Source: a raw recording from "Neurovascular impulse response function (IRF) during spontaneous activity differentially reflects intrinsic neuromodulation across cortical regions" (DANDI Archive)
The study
The authors image the dorsal cortex of awake, head-fixed mice with a wide-field microscope during spontaneous activity, and ask whether the coupling between neuronal activity and blood vessels depends on neuromodulation and arousal.

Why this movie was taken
It is one of many resting-state recordings, not chosen for its content, so it may be uneventful. Female Thy1-jRGECO1a mouse with a GRAB norepinephrine sensor; no stimulus. One of two imaged hemispheres, front up, midline at left (the picture may be rotated or mirrored). Four simultaneous panels of the same field, left to right: neuronal calcium (jRGECO1a dF/F, -4.1 to +12.4%); norepinephrine (GRAB-NE dF/F, -2.2 to +10.2%); total hemoglobin change (blood volume, -4.5 to +2.1 uM); deoxyhemoglobin change (-5.6 to +3.0 uM). Brighter means more. Processed change-from-baseline data, smoothed, masked in black, two frames averaged; 0.2 s per frame, 0 to 37.4 s, an excerpt of a longer run. Single cells are not resolved; vessel outlines or dimming in panels 1-2 can be artefacts. No scale. Recorded separately: pupil 0.26-0.30 of eye diameter until about 13 s, 0.30-0.34 until about 27 s, then 0.36-0.40; whisking low until about 10 s, then intermittently higher, and sustained from about 24 s.

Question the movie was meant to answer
How do calcium, norepinephrine and hemoglobin vary together over time and across cortex as arousal changes spontaneously?

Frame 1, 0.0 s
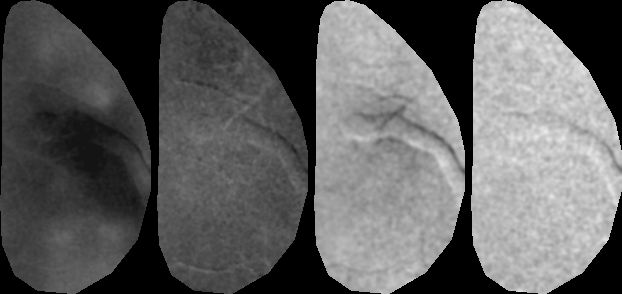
The dorsal cortex of an awake, resting mouse is the system here: excitatory, mainly pyramidal, neurons whose calcium rises with firing (jRGECO1a), noradrenergic axons whose release GRAB-NE reports, and the pial and deeper vessels that feed the tissue. In general, active neurons and astrocytes signal arterioles to dilate about a second later, so blood volume rises and the excess oxygenated inflow washes out deoxyhemoglobin. Norepinephrine, released widely from locus coeruleus axons as arousal rises, can change neuronal firing and also constrict arterioles, so the recording asks whether blood follows local calcium, norepinephrine or both.

At the start the animal is in low arousal, with a small pupil and little whisking. Neuronal activity is already uneven: calcium is below baseline in a central-to-lateral territory, probably somatosensory cortex, while a patch just in front of it and the posterior cortex, probably visual, are relatively more active. Norepinephrine is low and fairly uniform, without a matching hole. Total hemoglobin sits near baseline and deoxyhemoglobin perhaps slightly above it, with no evident hyperemia. The quiet territory has no clear vascular counterpart yet, either because blood lags or because coupling is weak. Paired dark and light borders along the large lateral vessel probably reflect slight movement rather than constriction.

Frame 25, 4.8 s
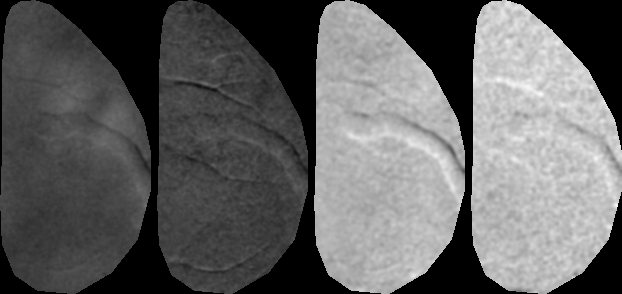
Cortical networks are cycling between quiet and active states within about a second while arousal stays low, as expected of spontaneous slow activity in a resting mouse. The anterior patch fires four brief bursts, near 0.2, 0.9, 1.5 and 2.1 s, while much of the territory behind it stays silent; at 0.4 s medial and posterior neurons also fire together, for well under a second. By 3.2 s silence covers frontal and anterolateral cortex, including the former patch, while posterior neurons stay relatively active. Neurons around and behind the large lateral vessel flare weakly at 4.4-4.6 s, and by 4.8 s only a faint rise remains around the anterior patch. The initial hole was therefore a passing network state.

Blood volume rises over frontal cortex, by just over 1 uM at 1.2-1.4 s, deoxyhemoglobin dips smoothly and broadly to its lowest at 1.6 s, and both have reversed by about 3.4 s. This resembles brief hyperemia, perhaps driven by the earlier anterior bursts, but it spreads far beyond the active patch. GRAB-NE dims in the same frontal region; less norepinephrine could relax arterioles, but residual hemoglobin absorption is a sufficient explanation. Norepinephrine ends low and nearly uniform, so there is no evident release surge behind these calcium swings.

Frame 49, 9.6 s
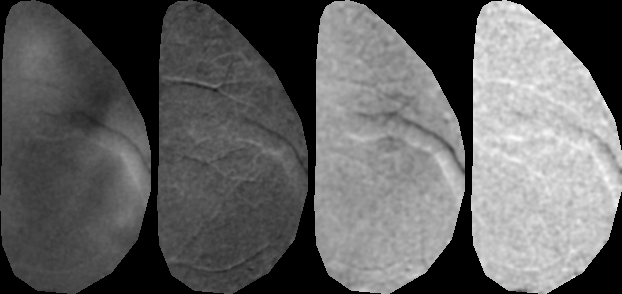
Lateral cortical networks now fire in brief bursts that are followed by silence, as expected of synchronized slow activity at low arousal. Neurons along the lateral edge flare at 5.2 s; by 5.6 s activity has shifted to a central-to-lateral territory, probably somatosensory, with a smaller anterior patch. By 6.4 s the core has fallen quiet, leaving weak posterolateral activity at 6.4-6.6 s. A stronger burst fills the lateral edge at 7.2 s; at 7.4 s only a rim around a darkening centre is still active, and by 7.8 s the area is well below baseline. Recurrent excitation probably ignites each burst, then potassium currents and inhibition end it. Lateral and medial frontal neurons fire again at 9.2 s and remain active at 9.6 s. The rim suggests local spread, though separate bursts remain possible.

Norepinephrine shows no matching surge, so these swings probably arise within cortical and thalamocortical circuits. No matching lateral hyperemia follows the 7.2 s burst; blood volume instead drifts slightly down across cortex. Deoxyhemoglobin drifts slowly and evenly, falling toward baseline by about 7 s and then rising again, with no relation to single bursts.

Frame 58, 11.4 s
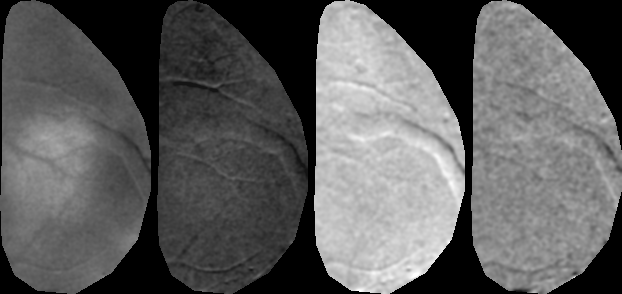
Blood now enters the whole hemisphere while a large neuronal burst ignites in medial and central cortex. Medial frontal neurons stay active to 10.4 s, when lateral cortex flares again; by 10.8 s part of lateral cortex is silent and a narrow central band is active. At 11.0 s neurons fire together across medial-central and posterior cortex, within one 0.2 s frame, perhaps recruited from that band; the burst eases but persists at 11.4 s.

Total hemoglobin climbs from about 10.4 s, earliest over frontal cortex, and deoxyhemoglobin falls across the field from about 10.6 s: the signature of oxygenated inflow exceeding consumption. This hyperemia begins before the large burst and ignores its borders, so that burst cannot have started it. Earlier frontal and lateral firing could have, or a systemic change as whisking begins; in other awake mice, breathing that quickens with movement raises oxygenation throughout cortex [PMC6893036].

GRAB-NE stays low and dims slightly, most frontally, so there is still no norepinephrine surge. Falling norepinephrine could relax arterioles, but hemoglobin absorption could mimic the dimming.

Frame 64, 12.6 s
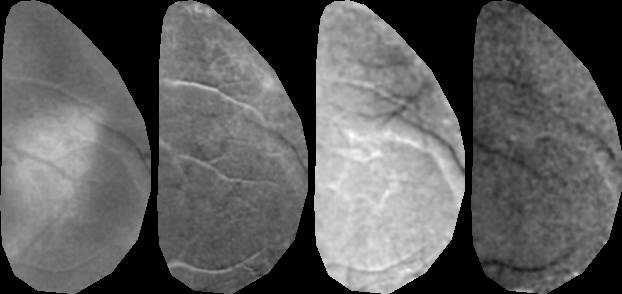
Blood flow, uniform at first, now divides by region: central arterioles probably dilate while anterior ones constrict. Neurons in medial-central cortex hold their burst for over a second, with a sharp lateral border from 11.6 s that may follow an area boundary; lateral and frontal neurons stay quieter. From 12.2 s, branching vessels in and behind the active territory gain hemoglobin, a delay of about a second that fits neurovascular coupling. Deoxyhemoglobin keeps falling, most clearly medially and along large vessels, probably veins now carrying more oxygenated blood.

Frontal cortex instead loses blood volume, with branching anterolateral vessels losing most by 12.6 s. GRAB-NE steps up at 11.8 s, eases, then rises broadly by 12.6 s, brightest anterolaterally. Whisking has begun and the pupil soon widens, so locus coeruleus release is plausible, and norepinephrine could drive the constriction where local activity does not oppose it. Reduced hemoglobin absorption could exaggerate the frontal sensor rise, but explains less of it posteriorly, where blood volume stays high.

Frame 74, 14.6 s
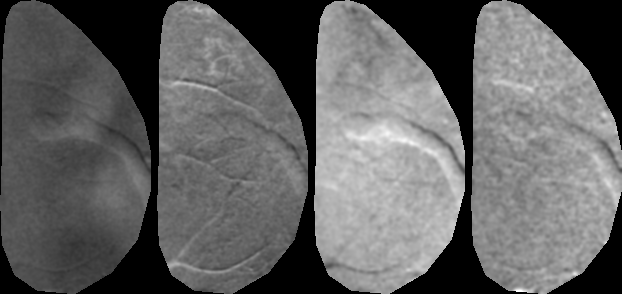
Norepinephrine probably rises across the hemisphere while medial-central neurons reach one last peak and then shut down. Calcium doubles in the anterolateral corner of the burst to peak at 12.8-13.0 s, falls steeply by 13.6 s, and is near baseline over most cortex by 14.6 s, with a weak new lateral rise. Inhibition and potassium currents probably end the firing; the sensor's own decay smooths its end.

Deoxyhemoglobin climbs back toward baseline everywhere. Frontal volume stays low to about 14 s and only partly recovers by 14.6 s. Reduced inflow there would let neurons and glia extract more oxygen from each volume of blood. Central volume stays slightly raised and subsides more slowly than calcium.

GRAB-NE climbs to about 3.6% by 13.6 s, its largest rise so far, and eases only slowly. The fine frontal mesh over blood-poor vessels shows that lost hemoglobin absorption exaggerates the signal there, perhaps by half. In medial-central cortex, however, the sensor rises from about 1% to 3% although blood volume is higher than at rest, which lost absorption cannot explain. Release during this whisking bout and pupil dilation is the likelier cause.

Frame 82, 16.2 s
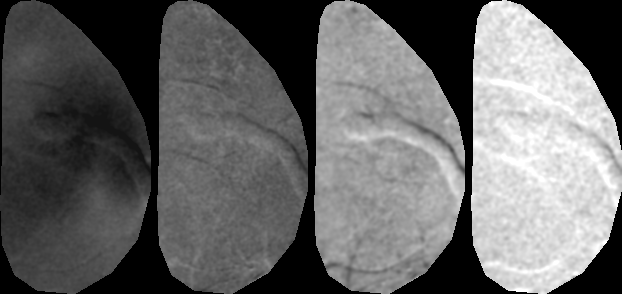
The hyperemia gives way to relative oxygen depletion as cortical networks enter a deep quiet state. A modest posterolateral burst lingers to 15.2 s, shifts toward the lateral edge at 15.4 s and is nearly gone by 15.6 s. By 16.0 s calcium is below baseline everywhere, deepest anterolaterally; central and medial neurons fall further by 16.2 s, while medial frontal and posterolateral neurons partly recover.

Total hemoglobin falls by 15.2-15.4 s, frontally and posteriorly most. Deoxyhemoglobin climbs steadily from 15.0 s, by nearly 3 uM to 16.2 s, and is strongest along large vessels, probably veins. Since neurons are quieting and the climb follows the volume loss, slower inflow explains this better than greater oxygen use, perhaps as a post-hyperemic undershoot or systemic swing. The deoxyhemoglobin rise is nearly uniform, so absorption alone cannot explain the patterned calcium loss.

GRAB-NE rises again from 14.8 s, to nearly 4% at 15.4-15.8 s, then drops by 16.2 s. Central volume falls by about 1 uM meanwhile, so lost absorption may supply perhaps half of this second rise, and renewed release the rest. The frontal mesh strengthens and fades with blood volume, so its fine detail is absorption.

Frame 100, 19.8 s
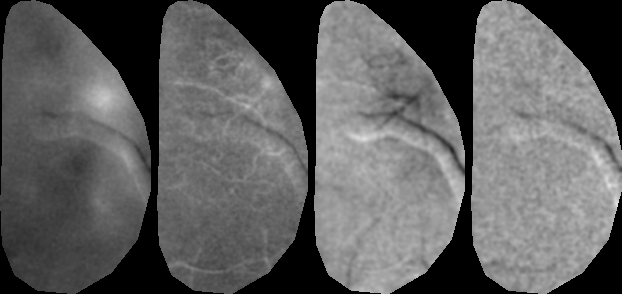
Oxygenated blood returns across the hemisphere although most neurons stay quiet, so recent local firing is unlikely to be its main cause. Deoxyhemoglobin stays high to about 17.2 s, then falls to below baseline by 19.2 s, with the probable veins fading too. Frontal blood volume rises at 18.0-18.6 s; no strong frontal burst is seen in the preceding two seconds. Slow arteriolar vasomotion or a systemic swing may explain these recurring hyperemias.

The silent territory wanders: anterolateral to about 17.0 s with a remnant at 18.0 s, posterolateral at 18.6 s, posterior-central at 19.2 s. Neurons then fire in front of the large lateral vessel, concentrating into an anterolateral focus by 19.8 s.

The branching vessels beside that focus lose hemoglobin from 19.4 s, as at 16.8-17.4 s, probably by arteriolar constriction; local dilation may simply not have arrived yet. GRAB-NE steps up only at 19.8 s, so the constriction starts first and this norepinephrine rise did not trigger it. Its vessel mesh implicates absorption, but the rise reaches central and posterior cortex, where volume falls less, so some release is likely too.

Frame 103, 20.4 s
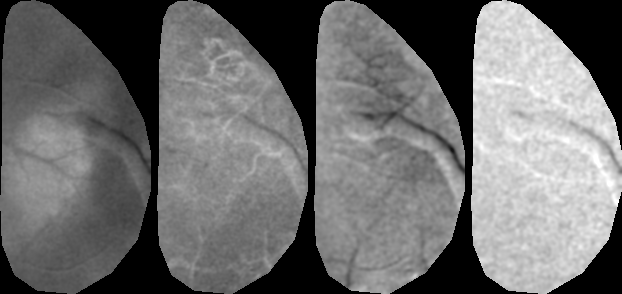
Medial-central neurons ignite together at 20.4 s, within one 0.2 s frame, after the anterolateral focus has faded. A weaker flare just behind the large lateral vessel at 20.0 s had nearly gone by 20.2 s; it may have primed this territory, but continuous spread is not visible. The sharp lateral border resembles that of the 11.0-13.0 s burst, supporting a recurring network limited by area boundaries, while posterolateral neurons stay quiet.

Blood volume reaches its lowest level so far at 20.2 s, most strongly frontally and anterolaterally. Deoxyhemoglobin climbs across the hemisphere from 20.0 s, before the burst, so the burst's oxygen use cannot have started it. It follows the volume loss by under a second, favouring slower inflow.

Branching anterolateral vessels begin regaining hemoglobin by 20.4 s, perhaps as delayed dilation to the earlier focus. GRAB-NE completes its step to almost 4% at 20.0 s and holds there. Lost absorption probably accounts for part of it, but central cortex rises as far as frontal cortex while losing less blood, so brief release remains likely. No hyperemia matches the new burst yet.

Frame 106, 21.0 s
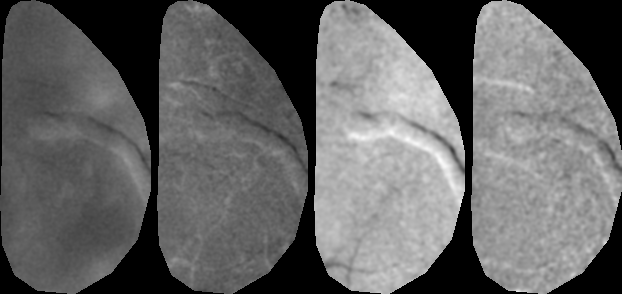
The medial-central burst collapses as oxygenated blood enters the whole hemisphere. Calcium has eased by about a third at 20.6 s, when a lateral pocket of neurons beside it is below baseline, halves by 20.8 s and is near baseline by 21.0 s. That smooth decline may be little more than the indicator clearing after one brief volley, unlike the sustained burst at 11.0-13.0 s, so inhibition probably ended the firing early. By 21.0 s a small group of neurons in front of the large lateral vessel is active again.

Total hemoglobin rises from 20.4-20.6 s, most strongly anterolaterally, and the blood-poor branching vessels there refill. That fits delayed arteriolar dilation to the 19.8 s focus, but the rise extends far beyond it, so a systemic swing or vasomotion probably contributes. Deoxyhemoglobin falls by 21.0 s while a few vessels, probably veins, stay relatively high, as if tissue washout precedes venous drainage.

GRAB-NE falls broadly, from about 4% to 2% by 21.0 s, and its frontal mesh fades as blood returns. Returning hemoglobin, just over 1 uM, may explain around half of that; clearance after a brief release could explain the rest.

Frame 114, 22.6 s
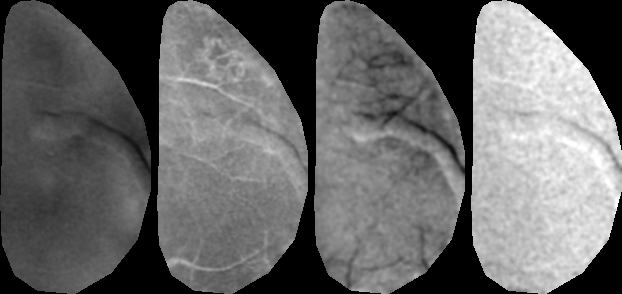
Arterioles probably constrict across the hemisphere as another hyperemia ends and lateral cortical networks fire and fall silent. Neurons behind the large lateral vessel are active from 21.2 s, form a compact patch at 21.6 s and shift posterolaterally by 21.8 s, when the anterolateral patch also flares. By 22.6 s most cortex is quiet, with weak activity at the lateral edge.

Deoxyhemoglobin is lowest at 21.4-21.6 s, when the large transverse vessels also become deoxyhemoglobin-poor, supporting veins receiving the washed-out blood after the tissue. Branching anterolateral vessels start losing hemoglobin from about 21.4 s and posterior ones follow; deoxyhemoglobin then climbs steadily everywhere, by about 3.5 uM to 22.6 s. With neurons quieting, reduced inflow explains this better than greater oxygen use. The anterolateral loss starts before the 21.8 s flare beside it, so local firing is not commanding it, though later dilation remains possible.

GRAB-NE rises broadly from 21.6-21.8 s to over 4% at 22.4 s, slightly after the vessels begin to empty. Its mesh implicates hemoglobin absorption for roughly half of the rise; norepinephrine release could contribute to prolonging the constriction but did not start it.

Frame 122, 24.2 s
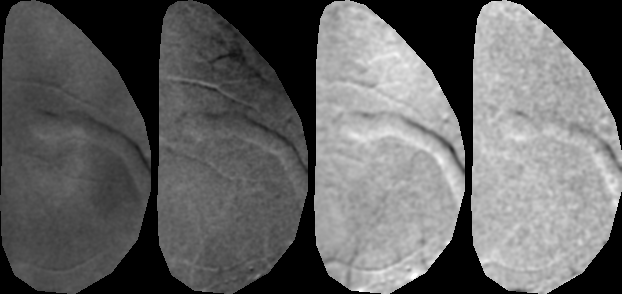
Anterior arterioles probably relax again, starting another hemisphere-wide hyperemia while neuronal activity passes from lateral to frontal cortex. Neurons behind the large lateral vessel flare at 22.8 s and fall below baseline by 23.2 s. Anterolateral, then broader frontal neurons activate by 23.6 s; a medial frontal patch lasts to 24.0 s, and by 24.2 s only posterolateral quiet stands out.

The blood-poor anterolateral branches refill by 23.2 s, and frontal blood volume climbs to 24.2 s. This starts before the broad frontal firing; the 21.8 s anterolateral flare could have contributed through delayed dilation, but the posterior rise suggests vasomotion or a systemic swing too. Deoxyhemoglobin lingers in large vessels, probably veins, to 23.6 s, then falls everywhere by 24.0 s as oxygenated inflow washes it out.

GRAB-NE declines, and a frontal branch turns dark exactly where hemoglobin rises, strengthening the absorption explanation. No norepinephrine surge accompanies the onset of sustained whisking yet.

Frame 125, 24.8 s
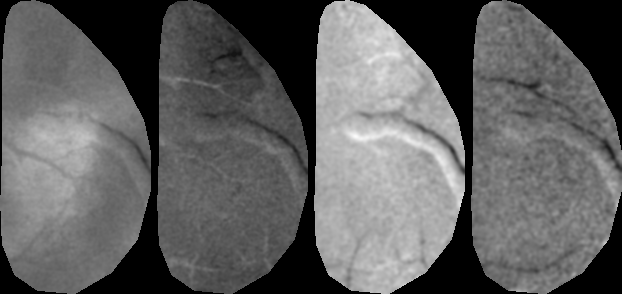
Medial-central neurons ignite again as sustained whisking begins, while an earlier-started hyperemia washes out deoxyhemoglobin. Calcium is only faintly raised behind the large lateral vessel at 24.4 s. It rises across medial-central cortex by 24.6 s and strengthens and spreads posteriorly by 24.8 s. Calcium also rises more modestly elsewhere. The sharp lateral border recalls the 11.0 and 20.4 s bursts, supporting a recurring network. Arousal- or movement-related thalamocortical drive could be recruiting it: the first burst also came with a strong whisking bout, and only the brief 20.4 s one came without sustained whisking.

Frontal blood volume peaks around 24.4-24.6 s, then eases slightly, leaving volume high across the hemisphere. Because this inflow preceded the burst, the burst did not start it. Deoxyhemoglobin falls steadily, and by 24.8 s the transverse vessels are poorer in it than the tissue, again fitting veins receiving oxygenated blood. It was still above baseline at 24.2 s, so I called the washout too early.

GRAB-NE stays low, dimmest frontally, so no norepinephrine surge accompanies ignition, although hemoglobin absorption could hide a small one.

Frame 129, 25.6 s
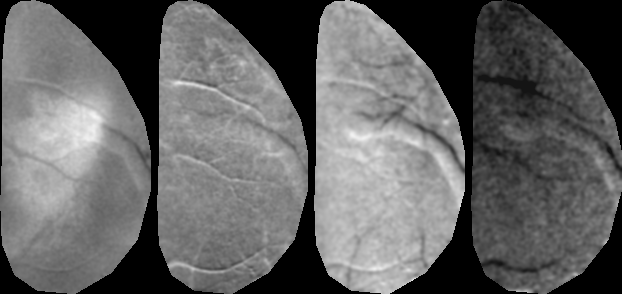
Medial-central neurons sustain and strengthen their burst while norepinephrine probably begins to rise across the hemisphere. Calcium dips slightly at 25.2 s, then strengthens by 25.4-25.6 s, most at the anterolateral corner, as in the 11.0-13.0 s burst; lateral and frontal neurons stay quieter. Continued recurrent or arousal-related thalamocortical drive could be maintaining it.

GRAB-NE brightens gradually from 25.0 s, then steps up everywhere by 25.6 s. Posterior and central cortex brighten although their blood volume stays high, so lost hemoglobin absorption explains this poorly; locus coeruleus release, about 1-1.5 s after sustained whisking began, is the likelier cause, as during the earlier whisking bout. The bright transverse vessels and frontal mesh are still probably absorption residue.

Fine frontal and anterolateral vessels start losing hemoglobin by 25.2 s, before the large sensor step, perhaps by constriction, while central volume remains high. Deoxyhemoglobin nonetheless falls steeply, most strongly frontally and in the probable veins, so the earlier oxygenated inflow is still washing through. Renewed dilation to this burst is not distinguishable.

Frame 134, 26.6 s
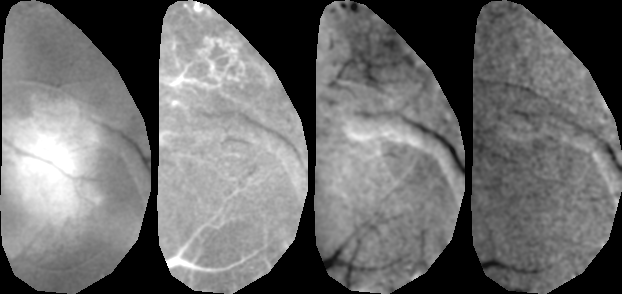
Norepinephrine probably rises across the whole hemisphere now as arterioles constrict, most strongly where neurons are less active. GRAB-NE steps up by 26.0 s and reaches 6% by 26.6 s, including in central cortex, where blood volume falls by only about half a micromolar, so lost hemoglobin absorption cannot be the main cause. Its bright frontal mesh and posterior branches do mirror vessels losing hemoglobin, and remain partly absorption.

Those branching vessels darken frontally and at the posteromedial edge by 26.0 s, then along a tree reaching laterally. They lack matching deoxyhemoglobin traces, as expected of constricting arteries. Medial-central cortex keeps more blood, probably because local activity opposes constriction there. Frontal calcium is itself above its resting level, so constriction there is not simply the consequence of silence.

Neurons in the anterolateral corner peak at 25.8 s; firing then spreads posteriorly, and by 26.4-26.6 s it is strongest in a medial-central core. The burst has shifted rather than simply persisted, perhaps through recurrent recruitment.

Deoxyhemoglobin bottoms out at 25.8-26.0 s, with a sharp-edged medial and frontal patch that may be partly measurement, then climbs across the hemisphere; falling inflow explains this better than the burst's oxygen use.

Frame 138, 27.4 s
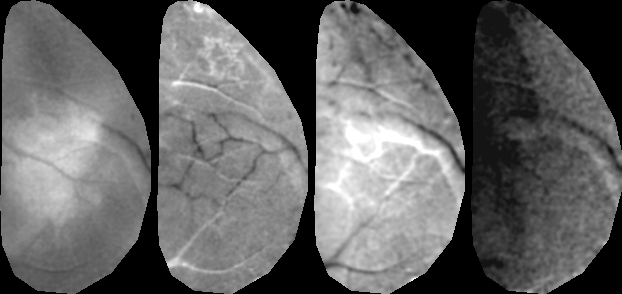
Arterioles feeding the medial-central burst probably dilate now, the clearest neurovascular response so far. Branching vessels within and behind the active territory fill from 26.8 s and strengthen to 27.4 s, about a second after its anterolateral neurons peaked. They leave no matching bright deoxyhemoglobin traces, as expected of arteries. Frontal blood volume also partly recovers where neurons stay less active, so easing constriction or a systemic swing contributes.

Neurons remain strongly active to 26.8 s, then wind down, last in the anterolateral corner and a medial-central patch. Deoxyhemoglobin rises to about 1 uM below baseline at 27.0 s, then plunges by 27.4 s as inflow outpaces consumption. Its deepest loss runs along the medial edge into frontal cortex, ignoring the burst's borders, so washout is not purely local; so abrupt a drop may be partly measurement.

GRAB-NE falls centrally, from about 6% to 3%, and its dark branches match the filling arteries, so added absorption explains at least half of that fall. The central signal still stays above its resting level although the tissue holds much more blood than at rest, and the frontal signal stays near 5-6%, so norepinephrine probably remains raised.

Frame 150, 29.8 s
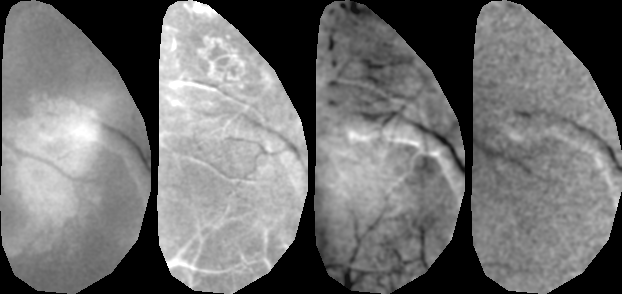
Neurons and arterioles in medial-central cortex now show sustained, matched activation, before constriction returns around them. Calcium strengthens to a peak at 28.0 s, eases by 28.6-29.0 s, then recovers unevenly to 29.8 s, most in the anterolateral corner, so the earlier wind-down was only a lull. Arterial branches there stay full through 28.8 s. Deoxyhemoglobin stays low in that territory and its draining vein, suggesting local oxygenated inflow. The broader, sharp-edged medial loss at 27.4 s is largely gone by 27.8 s and recurs for a single frame at 29.6 s, so I now consider it mostly measurement.

From about 29.0 s, frontal and posterior branches lose hemoglobin, probably by constriction. By 29.8 s one diagonal branch remains filled near the active corner but is depleted farther posteriorly, suggesting that local activity opposes constriction along a single arterial tree. Deoxyhemoglobin returns toward baseline as inflow wanes.

GRAB-NE rises broadly from 29.0 s, to nearly 7% by 29.8 s. Its vessels still mirror blood volume, but central cortex exceeds 5% with blood volume near baseline, where it read about 1% at rest. Norepinephrine release under sustained whisking and a wide pupil is therefore likely.

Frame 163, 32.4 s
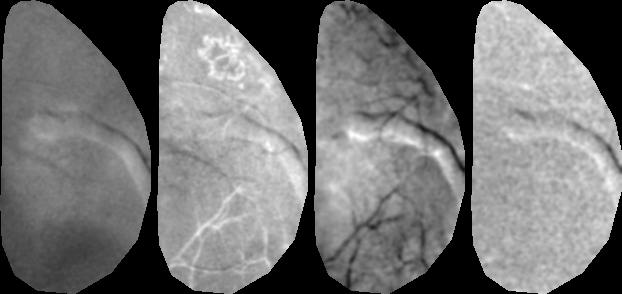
Medial-central neurons drive their strongest burst yet and then wind down, while their blood supply outlasts the firing. Calcium peaks at 30.8 s across the whole territory, near 12%, halves by about 31.6 s and is down to roughly 3% at 32.4 s, still above its resting level. Neurons behind the large lateral vessel stay active longest, and posterior neurons dip slightly below baseline by 32.4 s. Whisking and pupil size remain high, so arousal alone cannot sustain this network; inhibition probably ends it.

Medial-central tissue gains hemoglobin at 31.4-31.8 s, about a second after the peak, again fitting neurovascular coupling. Frontal vessels lose most blood at 30.4-31.2 s, then partly recover. Posterior arterial branches deplete progressively forward, even toward the active corner while its neurons still fire, so local activity opposes constriction less reliably along that tree than I suggested.

Deoxyhemoglobin dips at 30.4 s but is already near baseline at the calcium peak, and edges above it by 32.4 s. A widespread loss of inflow is the likelier reason, although central volume remains high.

GRAB-NE exceeds 7% at 30.6 s. Central cortex matches this at a blood volume no lower than at rest, when it read about 1%, so most of its rise is probably norepinephrine. It then dims centrally as blood arrives and stays bright along depleted branches, which is absorption.

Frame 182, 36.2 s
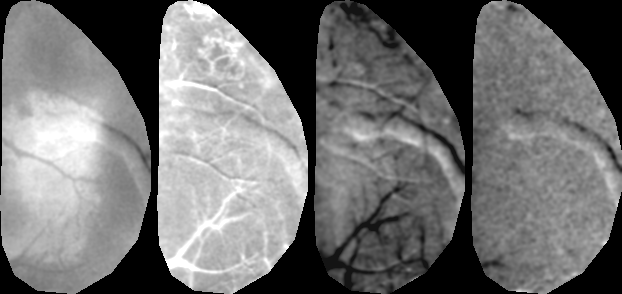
Norepinephrine stays high for seconds while medial-central neurons fall silent and then reignite, and arterioles probably stay constricted across the hemisphere. Slight posterior silence lasts to 33.0 s and lifts by 33.6 s. Medial-central activity is near 1-2% at 32.6-33.2 s, rises modestly to 35.8 s, then jumps by 36.2 s, strongest in the anterolateral corner behind the familiar sharp lateral border. Its return during sustained whisking supports a recurrent network with its own recovery period, perhaps driven by arousal.

The central hyperemia drains from about 32.4 s. Frontal branches lose most blood at 35.2 s and partly recover, whereas the posterior arterial tree keeps emptying and is among its darkest at 36.2 s; dilation to the new burst has not appeared.

GRAB-NE never falls below about 5.5%, even while calcium is lowest, so local firing is not what holds it up. It rises at 35.0 s and steps above 7% by 36.2 s. Sustained release could maintain this constriction; lost absorption may add perhaps 1-2% as volume falls everywhere.

Deoxyhemoglobin stays at or above baseline to 35.6 s, highlighting probable veins, then plunges almost uniformly. With volume low, this is not ordinary hyperemia; faster transit or partly measurement is likelier.

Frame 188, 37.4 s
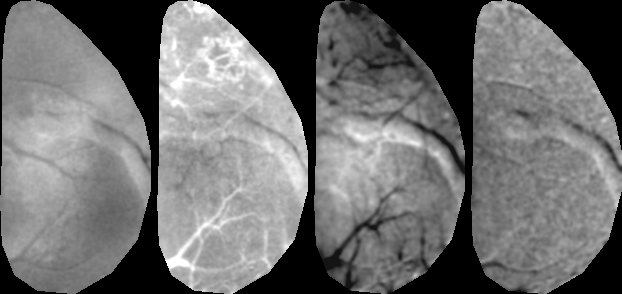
Medial-central arterioles now probably dilate to the latest burst as its neurons begin to quiet. Calcium stays high with a slight lull at 36.4-36.6 s, peaks again across the territory at 36.8 s, then falls to roughly 6-7% by 37.4 s, still well above rest; posterolateral neurons decline to about 2% and look dark only beside it. Central blood volume rises steadily from 36.4 s, and fine branches behind the large lateral vessel fill by 37.4 s, about a second after the burst strengthened, again fitting neurovascular coupling.

Frontal branches instead empty again from 36.2 s and stay depleted, probably by constriction, and the posterior arterial tree stays depleted though its forward end begins to recover. Deoxyhemoglobin rebounds by 36.8-37.0 s, so the plunge at 36.2-36.4 s was probably partly measurement. It then falls centrally but stays higher frontally, matching this split in inflow.

GRAB-NE dims centrally, with faint dark branches where arteries fill, but stays near 8% frontally. Hemoglobin absorption shapes that pattern, yet even the refilled central tissue reads about 5%, far above rest, so norepinephrine is probably still raised; it may sustain frontal constriction where local activity does not oppose it.

